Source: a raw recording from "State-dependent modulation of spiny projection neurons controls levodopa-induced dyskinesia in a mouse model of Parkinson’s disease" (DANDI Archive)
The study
The authors ask how parkinsonism and levodopa-induced dyskinesia change striatal acetylcholine release and its control by dopamine D2 receptors. Slices come from unlesioned mice, mice with a one-sided 6-OHDA lesion of dopamine neurons, and lesioned mice made dyskinetic with levodopa.

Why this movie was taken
It is one of many recordings made to compare electrically evoked release across these states and bath drugs. Here: acute sagittal slice (slice 2, ROI 1), dorsolateral striatum, male wild-type mouse, 6-OHDA lesion, no levodopa. Two-photon imaging of GRAB-ACh3.0, which brightens with extracellular acetylcholine. The four columns are separate trials at one site (the field can shift): no drug, 50 nM dopamine, 10 µM quinpirole (D2 agonist), 10 µM sulpiride (D2 antagonist); columns 2-4 were filmed 20, 29 and 58 min after column 1; washout is not stated. Top: fluorescence, lightly smoothed. Bottom: dF/F against each trial's pre-stimulus mean, heavily smoothed, -10% (black) to +40% (white), detector background not subtracted. One 1 ms, 0.3 mA pulse at 4.9 s, electrode about 200 µm away, outside the field. 75 frames, 0.2 s each, scanned line by line, so a straight band just after the pulse can be a timing artefact. Pixels 0.173 µm; motion and bleaching uncorrected.

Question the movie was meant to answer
Does the sensor signal change after the pulse, when and where, and does this differ between the bath conditions?

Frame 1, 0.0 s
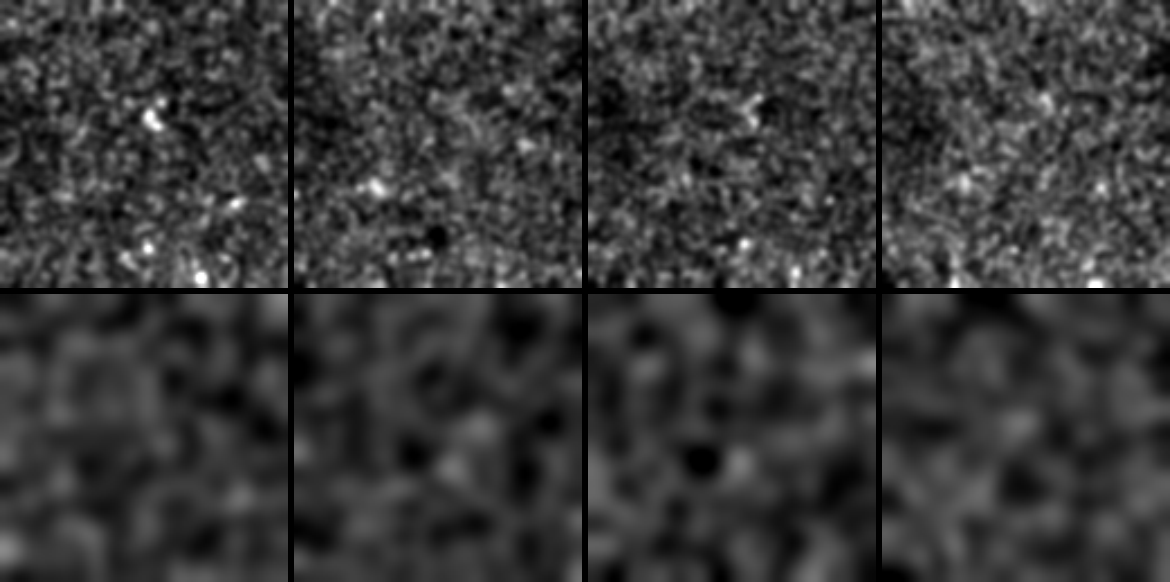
The dorsolateral striatum gets most of its acetylcholine from cholinergic interneurons, sparse cells whose dense axons fill the neuropil and fire tonically. Acetylcholine acts on muscarinic and nicotinic receptors until acetylcholinesterase destroys it, normally within a fraction of a second. Nigral dopamine axons restrain this release through D2 receptors on the interneurons and their terminals. In this mouse 6-OHDA has destroyed those axons, so the brake should have little natural ligand, although the receptors may remain, possibly with altered sensitivity. One pulse will probably excite cholinergic axons directly, along with other fibres. Dopamine and quinpirole then test whether D2 signalling can still suppress release, and sulpiride tests whether any D2 tone persists or reverses an agonist still present.

The tissue is now at rest, almost five seconds before the pulse. GRAB-ACh3.0 gives a dim, grainy signal across the neuropil in all four trials, with a few bright puncta that could be sensor-rich processes or autofluorescent material, and no clear cell body. The dF/F patches scatter around baseline without a shared pattern, as expected from photon noise, so I see no discrete release event. Because each trial is scaled to its own baseline, this cannot reveal whether tonic acetylcholine differs between drugs.

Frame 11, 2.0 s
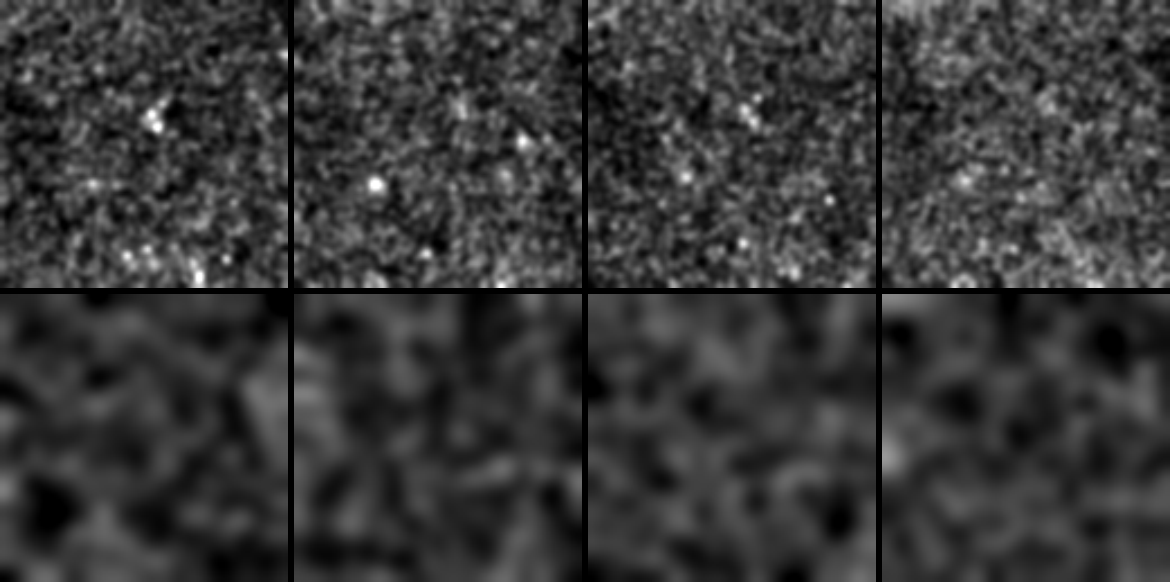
The neuropil stays at rest in all four trials, with no acetylcholine transient that stands out from noise. The dF/F patches rearrange from one frame to the next without persisting or spreading, whereas released transmitter binding the sensor should give a rise that lasts across frames or decays smoothly. Cholinergic interneurons often keep firing in slices, so tonic release may well continue here. Steady release balanced by acetylcholinesterase would be folded into the baseline, and brief local events could be lost in the photon noise.

The brightest puncta hold their places for two seconds, so they are fixed structures rather than release events; their flicker is no larger than the noise. Several recur in a similar arrangement across the drug trials, slightly displaced and unequal in brightness, suggesting that much the same patch of neuropil is being compared, perhaps at slightly different depths.

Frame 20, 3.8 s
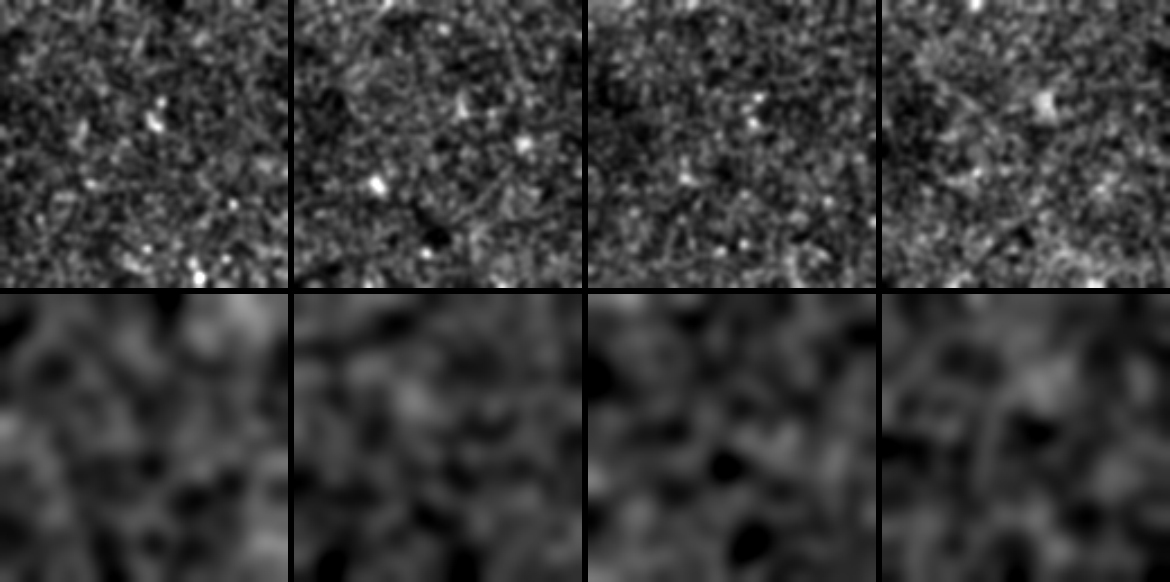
The cholinergic terminals still produce no resolvable release event in any of the four trials, with about a second left before the pulse. In slices, cholinergic interneurons commonly fire a few times per second, so this interval could include several spikes. If many local axons had released together, the sensor should have brightened across the neuropil. Instead, dF/F patches change place within a frame or two, which suggests that any ongoing release is weak, asynchronous or below the noise.

Under sulpiride, a small structure near the upper middle stands out at 2.8 s, sinks back at 3.0 s, and is bright again now with a dF/F patch over it. It sits close to where a bright process lies in the other trials, so photon noise on a fixed structure explains it better than local release freed from D2 control. The quiet baselines let a later tissue-wide rise be attributed to the pulse, but say nothing yet about the D2 brake.

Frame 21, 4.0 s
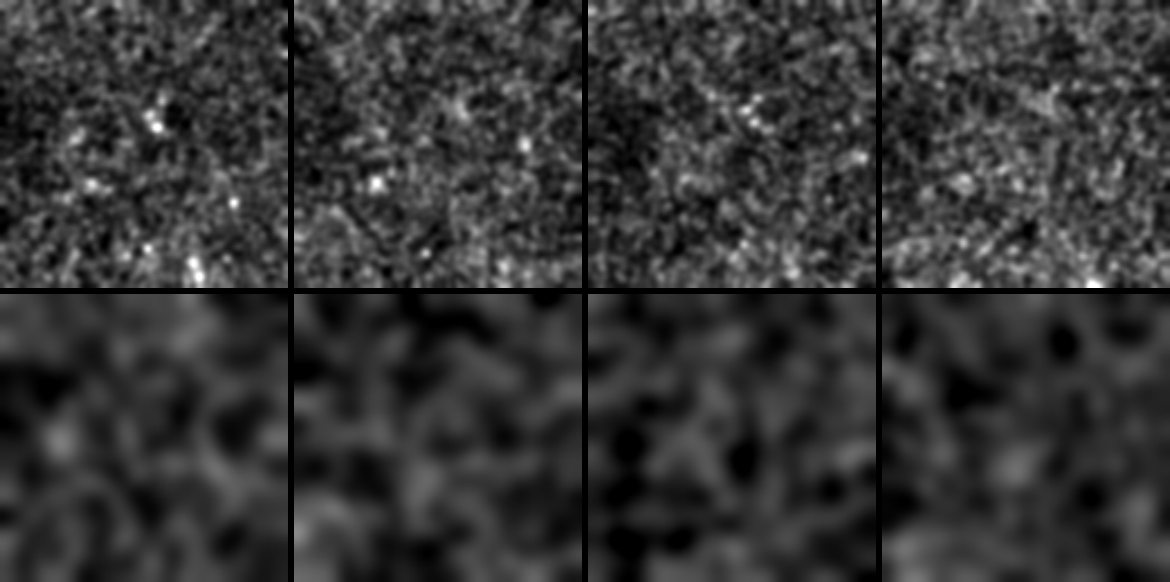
The cholinergic axons remain without a detectable release event in all four trials, about 0.9 s before the pulse. Under sulpiride, the small structure that stood out at 3.8 s is now much dimmer, and its dF/F patch has gone within 0.2 s. That loss gives no sign of sustained release freed by D2 block. It cannot exclude one small, brief event: acetylcholinesterase clears transmitter quickly and, although GRAB-ACh3.0 in cultured cells takes several hundred milliseconds to let go of acetylcholine, the tail of a weak local signal could already lie below the noise here. The structure has risen and faded before in this trial, which makes photon noise the simpler reading.

With no drug and in dopamine, the brightest puncta stay in place while the dF/F patches around them rearrange, so these puncta are probably stable sensor-rich or autofluorescent structures. Tonic acetylcholine could still differ between the drugs without showing here.

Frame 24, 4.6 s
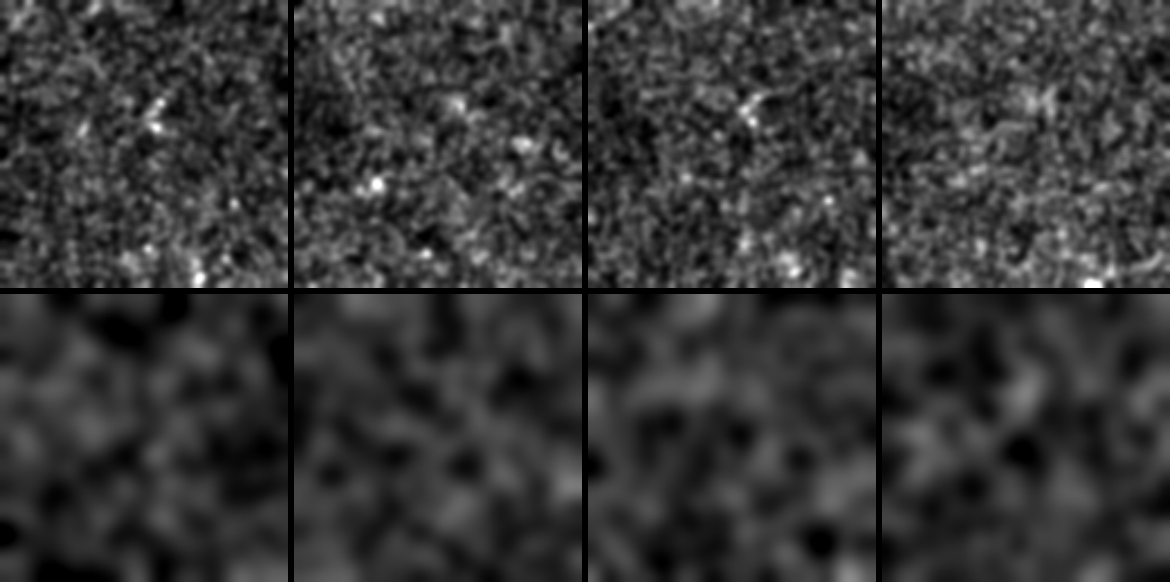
The striatal neuropil is still at rest in all four trials, about 0.3 s before the pulse, and the cholinergic axons show no resolvable release. The dF/F patches reshuffle with every frame and never build into a lasting rise.

Under sulpiride, the small structure that faded at 4.0 s is brighter again at 4.4 s and weaker now, with a faint dF/F patch nearby. A forked bright process in the corresponding place under quinpirole also varies from frame to frame, although D2 receptors should be activated there rather than blocked. This shared flicker fits one fixed, sensor-rich or autofluorescent process sampled with photon noise or slight focus drift, rather than repeated release at a terminal freed from D2 control.

Any tonic release is therefore still hidden in each trial's baseline. A broad rise lasting several frames after the pulse would stand out from this flicker, whereas a weak or very local response might not.

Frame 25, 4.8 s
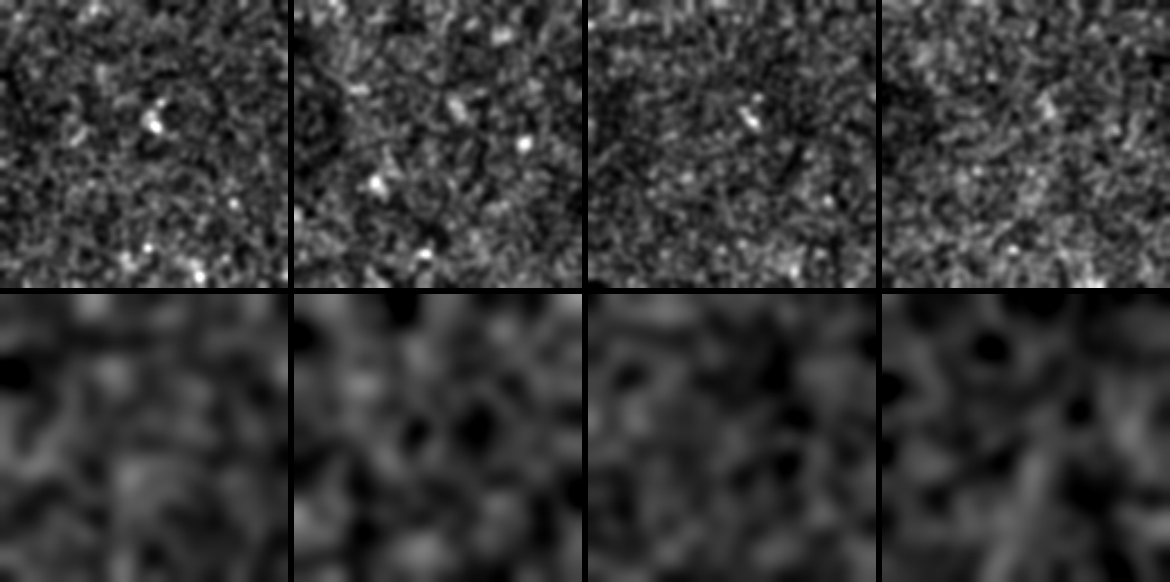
The cholinergic axons show no clear evoked release yet in any of the four trials, although this frame runs up to or across the pulse at 4.9 s. Because the frame is scanned line by line, its later lines may already follow the stimulus. Synchronous release would then show as a straight-edged step, with only the later-scanned part of the field raised, but no such step crosses the tissue here. With no drug, the lower neuropil looks slightly and more evenly raised in dF/F. Under sulpiride, a faint oblique streak has appeared low in the field. Both are within the earlier flicker, so neither counts as release unless it grows in the next frame.

The absence of a rise does not mean the pulse failed. In cultured cells GRAB-ACh3.0 needs roughly 100 ms to brighten, so even prompt release could be barely visible here. Any difference in D2 control is still untested. The bright puncta in dopamine hold their places, consistent with fixed structures.

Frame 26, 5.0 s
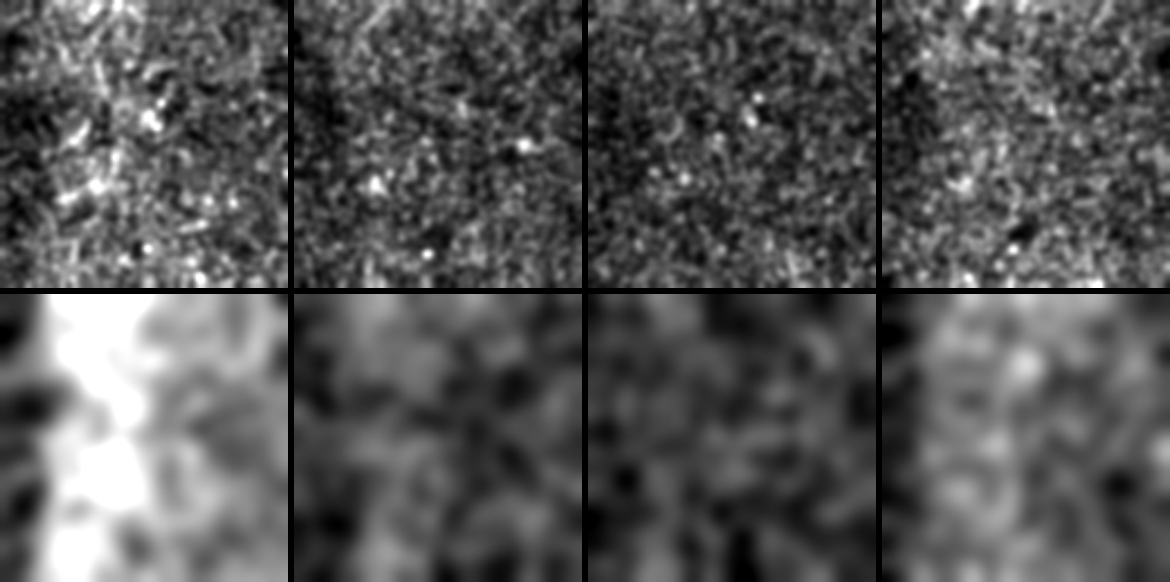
The pulse has made cholinergic axons release acetylcholine. With no drug, GRAB-ACh3.0 brightens across most of the neuropil, by about 22% on average and beyond 40% in a band left of centre, where thin sensor-bearing processes now stand out. Sulpiride gives a broad rise of about 9%, roughly two-fifths as large. Dopamine gives a small but real rise of about 4%, reaching about 10% in a similar band. Quinpirole shows at most a trace, near 1%.

This pattern fits D2 receptors that survived the lesion and suppress release when given an agonist, probably by reducing calcium entry at terminals; the partial block at 50 nM dopamine and the deeper one with quinpirole would then reflect how fully they are engaged. The larger response in the later sulpiride trial argues against rundown alone, though rundown or incomplete reversal may keep it below the drug-free response.

The leftmost strip stays dark in the three responding trials, with a straight edge. Those columns may have been scanned before the pulse or before the sensor responded, or may hold little sensor; if timing explains it, the band is not a hotspot map.

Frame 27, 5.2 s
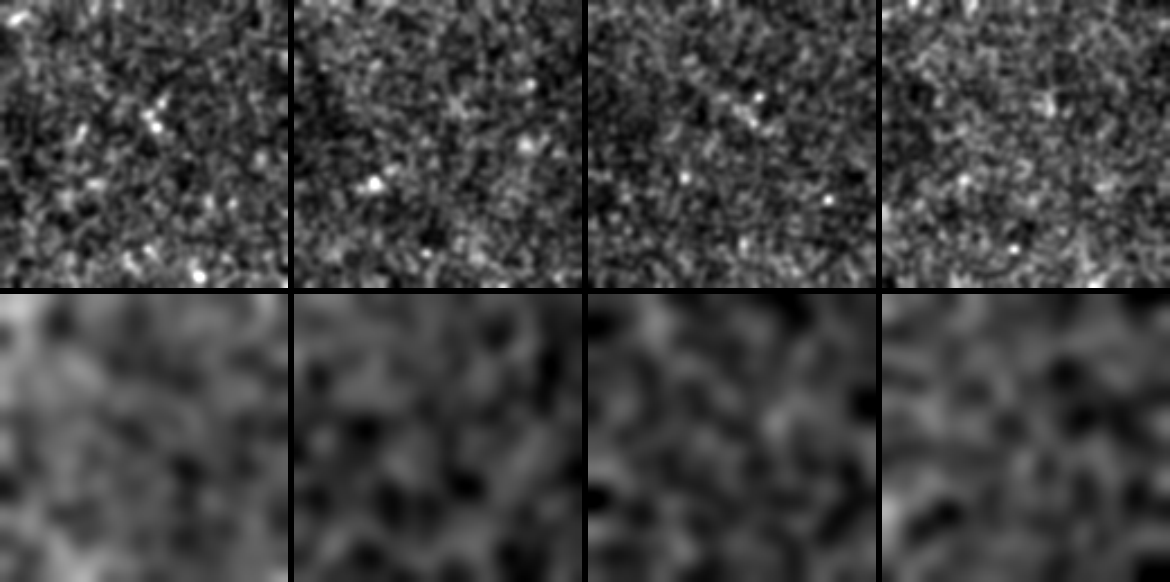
The acetylcholine transient is already collapsing, probably because acetylcholinesterase clears the transmitter and the sensor lets go of it. With no drug, the GRAB-ACh3.0 rise has fallen from about 22% to 7%, strongest at the left and fading rightward, and the briefly visible thin processes have sunk back into the neuropil. Sulpiride's smaller rise has dropped to about 3%, also highest at the left edge, so a little still stands above its flicker. Dopamine's small rise has returned to baseline, and neither dopamine nor quinpirole shows a delayed response. D2 agonism therefore seems to reduce release rather than postpone it, although rundown could contribute.

With no drug, the leftmost strip that was dark at 5.0 s is now raised, so it does contain sensor and was probably scanned before the signal rose. Scanning across the field left to right would join both frames into one sharp rise and decay: the level at the right edge at 5.0 s, about 14%, leads on to about 11% at the left edge now. That makes the band timing rather than a hotspot, and puts most of the decay within about 0.2 s.

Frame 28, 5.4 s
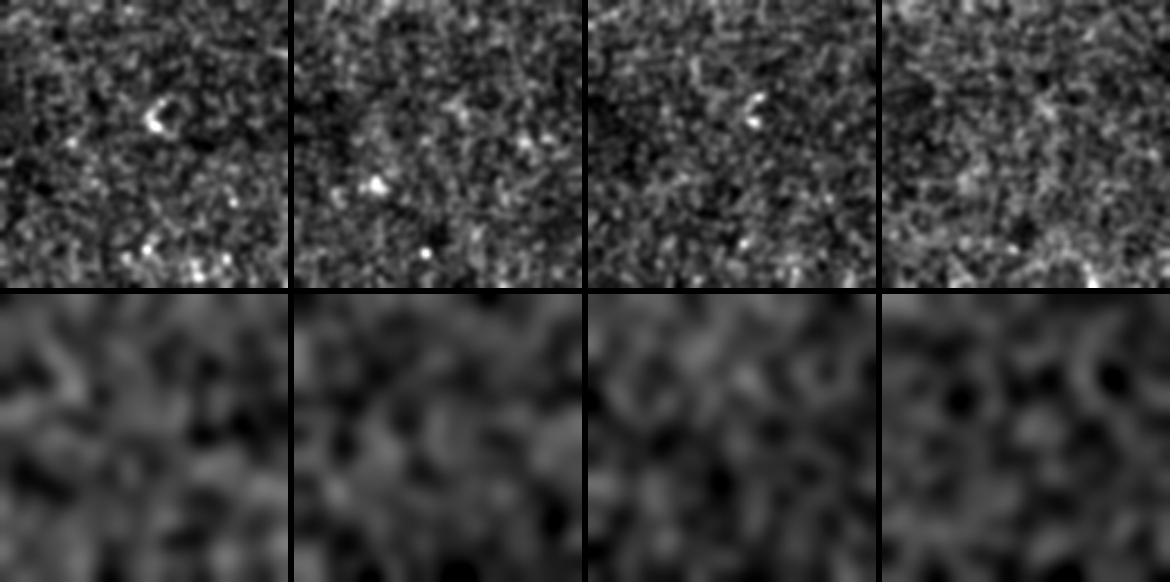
The striatal neuropil has cleared most of its evoked acetylcholine about half a second after the pulse. With no drug, the GRAB-ACh3.0 lift has dropped from about 7% at 5.2 s to about 2% averaged over the field. Bright and dark patches hide this by eye, but the average is still above every pre-pulse frame, so a small tail may remain. The raised left side has fallen too, which fits a shared transient sampled at slightly different times better than a lasting local source. Acetylcholinesterase is probably ending the signal, although the sensor's own unbinding also shapes this decay.

Sulpiride is back at its baseline, and dopamine and quinpirole still show no late rise. The single pulse therefore sets off no visible second wave of release, even with D2 receptors blocked. The hooked bright process stands out again with no drug and in a similar place under quinpirole, supporting a fixed structure at much the same site.

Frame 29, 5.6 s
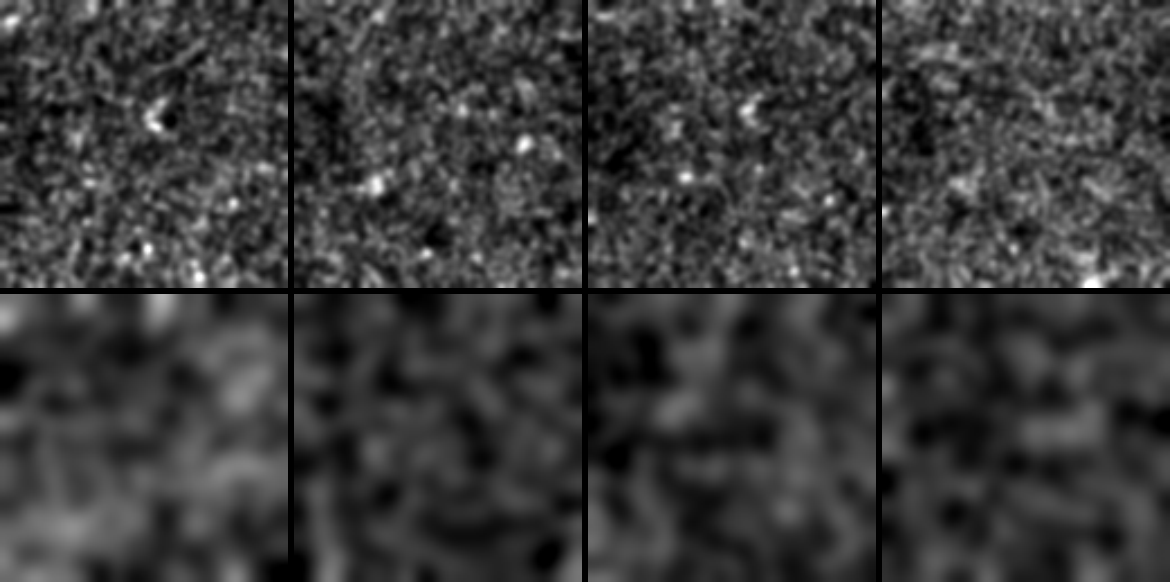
The striatal neuropil keeps a small acetylcholine tail with no drug, about 0.7 s after the pulse. GRAB-ACh3.0 there averages nearly 4% above baseline across the field, no lower than at 5.4 s and well outside its resting spread. Modest dF/F patches appear on the right, low in the field and at the upper edge while neighbouring areas darken. They do not continue the 5.4 s pattern, so photon noise probably decides where the tail looks brightest. The tail itself could be lingering transmitter, slow sensor unbinding, or extra firing by interneurons after the pulse; the field average cannot separate these.

Dopamine and quinpirole stay at baseline, which further weakens the idea that D2 agonism merely delays release. Sulpiride shows no prolonged tail either, so blocking D2 receptors does not visibly extend its smaller transient. With no drug, the hooked process and lower puncta hold their places through the decay, as fixed structures would.

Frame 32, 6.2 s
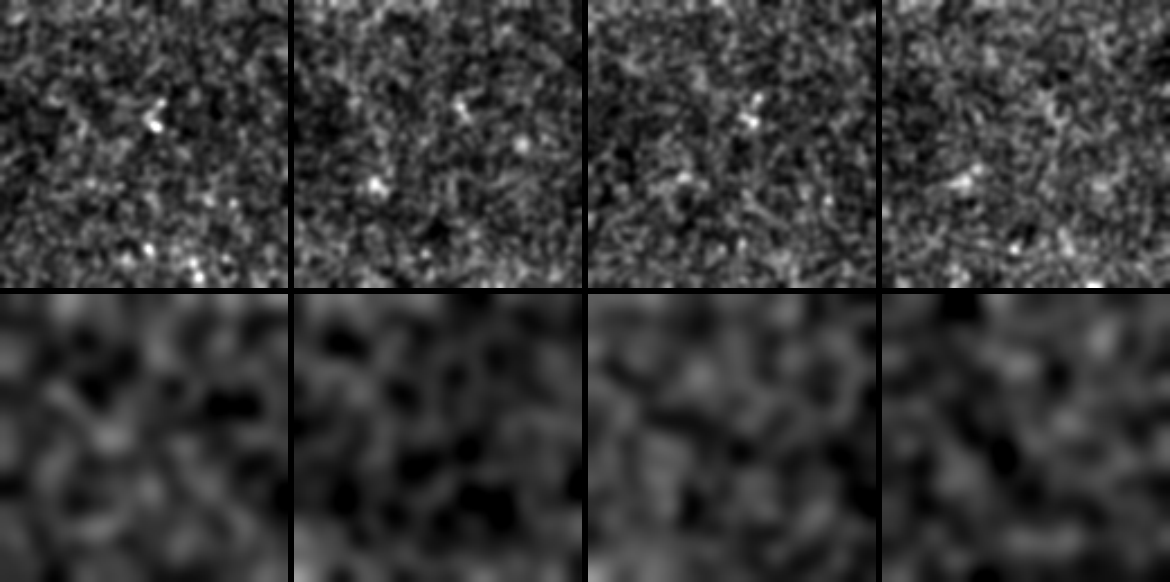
With no drug, the striatal neuropil has cleared the last of a small acetylcholine tail, about 1.3 s after the pulse. The GRAB-ACh3.0 patches kept moving, as noise does, but the field average stayed about 3% above baseline at 5.8 s and 2% at 6.0 s, and is now back at baseline. Elevation through every frame since the pulse supports a real tail, which could be residual transmitter, sensor unbinding or briefly raised firing. Bleaching would lower the signal gradually and would not make it fall from a plateau to baseline, so it explains this less well.

Dopamine darkens through its centre in this one frame, and its field average dips about 2% below baseline, slightly more than in any pre-pulse frame. A pause in cholinergic firing after the small evoked response could do that in principle, but one frame cannot separate it from noise or a brief focus change. Quinpirole and sulpiride show no sustained late rise, so the difference between drugs still rests on the brief evoked response.

